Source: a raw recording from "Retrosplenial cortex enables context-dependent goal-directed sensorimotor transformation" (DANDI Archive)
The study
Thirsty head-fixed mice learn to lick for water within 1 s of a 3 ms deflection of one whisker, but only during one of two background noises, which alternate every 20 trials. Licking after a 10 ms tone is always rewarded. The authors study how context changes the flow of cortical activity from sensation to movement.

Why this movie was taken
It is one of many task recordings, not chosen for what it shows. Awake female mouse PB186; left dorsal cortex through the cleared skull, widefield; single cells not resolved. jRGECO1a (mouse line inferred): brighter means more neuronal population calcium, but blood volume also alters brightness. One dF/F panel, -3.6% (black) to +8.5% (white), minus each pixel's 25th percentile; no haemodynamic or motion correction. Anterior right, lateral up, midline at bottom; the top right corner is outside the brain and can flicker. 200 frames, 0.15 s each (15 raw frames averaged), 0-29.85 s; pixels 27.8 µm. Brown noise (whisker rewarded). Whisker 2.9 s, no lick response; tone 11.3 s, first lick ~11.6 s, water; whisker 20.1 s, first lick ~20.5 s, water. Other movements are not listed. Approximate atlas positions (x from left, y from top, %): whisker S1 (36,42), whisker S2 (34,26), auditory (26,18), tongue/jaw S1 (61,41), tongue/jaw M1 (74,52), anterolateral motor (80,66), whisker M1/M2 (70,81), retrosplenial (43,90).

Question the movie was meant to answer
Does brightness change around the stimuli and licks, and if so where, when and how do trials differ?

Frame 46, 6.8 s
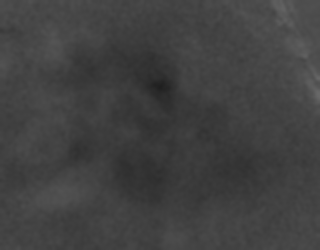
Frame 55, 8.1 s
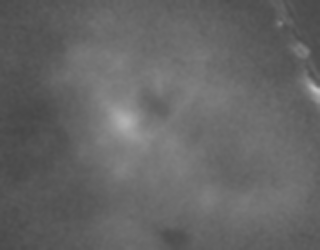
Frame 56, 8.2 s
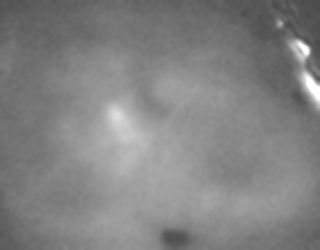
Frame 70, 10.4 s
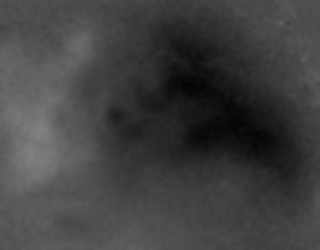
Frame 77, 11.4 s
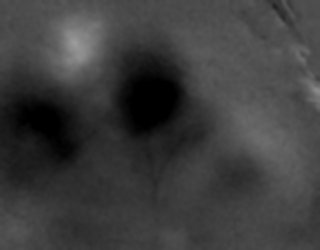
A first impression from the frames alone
The same separated sites flare together and fall silent together: a somatosensory-frontal pair, sometimes with visual cortex. Seen: at 5.1 s three separate foci brighten: one just anterior to whisker S1, a weaker one between the tongue/jaw and whisker motor areas, and one in probable visual cortex. At 10.9-11.4 s three dark patches sit at nearly the same places. The somatosensory-frontal pair is also dim within brighter surroundings at 8.2-8.4 s, and dark or dim together at 21.3-22.1 s after the second lick. My notes described these places one at a time and missed the pairing. Established: whisker S1 and frontal motor cortex have topographic reciprocal connections. Inference: the pair may be matched sensory and motor domains that gain and lose excitation as one unit, so a silent patch could be a network event and not only a local one. Positions were judged by eye and this is one 30 s recording.

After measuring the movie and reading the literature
Matched touch and movement spots vary together
In awake mice a small spot in the face-touch area of cortex and a small frontal motor spot about 3 mm away vary together relative to their surroundings in four of five calcium recordings, as expected for regions known to be wired together, but true shared silence is not shown and visual cortex is not a steady partner.

The strongest part of the first reader's claim, that the sites fall silent together, did not survive its test. In the ten deepest local S1 dark events of each of five calcium movies, the frontal site truly lost signal beyond its surroundings in 16 of 50, against about 13.5 by chance; in 30 of 50 it merely stayed behind a brightening neighbourhood. The visual member also fails: its correlation with S1 is within chance in five of five calcium movies, and at 5.1 s it was already lit before the flare, although it was dim with the others around 11.5 and 21 s.

What remains is real but modest. A patch just anterior to whisker S1 and a patch lateral to whisker motor cortex, 3.1-3.4 mm apart, jump together at 5.1 s and are dim relative to their surroundings at 8.2-8.4, about 11.4-12 and 21.3-22 s. Their local contrasts covary in four of five calcium movies, three of four mice; PB176 fails. In the main movie the coupling persists without the cited frames (0.44) and without post-lick frames (0.51). A frontal seed finds its best distant partner in the lateral somatosensory strip in those four movies, and in five of five the frontal peak moves laterally as the S1 seed moves forward.

Cautions apply. Without subtraction of local background the coupling is weak in the main movie (0.14). The single tdTomato movie has a residual correlation of 0.30 and a weaker topographic trend of the same sign (-0.43), so blood or optics may contribute, although no frontal spot appears around its S1 events. The frontal coordinate was tuned on these movies.

The likeliest cause is the known wiring between matched touch and movement maps, or common input to both. The nearest opened paper, PMC11469677, shows such a mirrored map with axons and optogenetic stimulation; PMC5328594 shows spontaneous barrel-motor coupling; the source paper computes seed correlations among whisker and frontal areas. New here is only that this coupling can be seen in single frames. Cause, direction, body part and spiking silence are untested: bins are 0.15 s, there is no haemodynamic correction, and whiskers and nose were not tracked here.

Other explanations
(1) Passive contrast: both sites stay level while neighbours brighten. Favoured for most dim episodes (about 65%): 30 of 50 dark events were contrast only, and after licks frontal raw signal rose in all four jRGECO1a movies with licks. Cannot make the bright pair at 5.1 s, nor r 0.51 without post-lick frames.
(2) Shared global or blood signal: dominates raw r (0.75 main, 0.93 tdTomato); as whole explanation about 8%. Against it, the pairing is focal and survives regression; for it, the control's residual r and topographic trend. One control movie is too few to dismiss it.
(3) Fixed-pattern artefact: a real one at (53,93) inverts with global brightness (r -0.82 to -0.95), but regressing it out leaves 0.59. Frontal contrast itself follows global signal inversely in PB175 (-0.58). 4%.
(4) Peripheral drive by whisking or nose movement: no movement record here, not excluded, compatible with the main explanation; 30-40% as trigger.
(5) Shared true silence as a network event: not supported, 16 of 50 against about 13.5 expected. 5%.

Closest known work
Nearest: PMC11469677 (opened, passages), same laboratory. Axons from whisker S1 and supplementary somatosensory cortex, and optogenetic stimulation with jRGECO1a wide-field imaging, show a mirror-reflected map, more lateral somatosensory sites driving more anterior frontal sites; it cites Ferezou 2007, Matyas 2010 and Mao 2011. Same: somatosensory site with a focal frontal partner. Differs: evoked, and its axis is mediolateral-to-anteroposterior, whereas I measured anterior S1 to lateral frontal.
PMC5328594 (opened, passages): spontaneous seed maps and spike-triggered maps link barrel and motor cortex, attributed to axons. Differs: average maps, no selected dark pairs.
PMC8285666 (opened, passages): whisker-evoked deactivation of tongue/jaw S1 and M1 together. Differs: evoked, other body part, trial average.
PMC13313688 (source; opened): seed correlations, as above.
PMC12632314 and PMC9876570 (abstract openings only): induced local ON/OFF periods; deactivation around ripples. 
Left as new: only that the known coupling is visible in single frames of these task recordings, as relative brightening and dimming.

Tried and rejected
True shared silence: 16 of 50, near chance, although contrast-only dark events looked positive in five of five movies (z -2.4 to -4.7). Visual cortex as steady member: 0 of 5; visual contrast even rose during S1 dark events in PB178 and PB175 (z 1.9, 2.9). Topography as proof of neural origin: tdTomato -0.43. Coupling equal in low and high states: PB186 second movie is weak in the lower thirds (0.07, 0.06) but 0.54 in the lower half after filtering. Coupling without local-background subtraction: weak. PB176 bright events: no frontal response (5/10, z -0.2). Direction: not recoverable at 0.15 s. Frontal coordinate (75,70.5)% was chosen after contrast maps of all movies had been seen, so it is not independent; at (71,70)% contrast r is 0.56, 0.58, 0.27, -0.10, 0.27.
Processing: averaging 15 raw frames can merge a sequence into simultaneity; percentile subtraction cannot create covariance; up to 12% of pixels are clipped black near frame 74; my local-background subtraction can turn surround brightening into dimness, and does in most dark events.

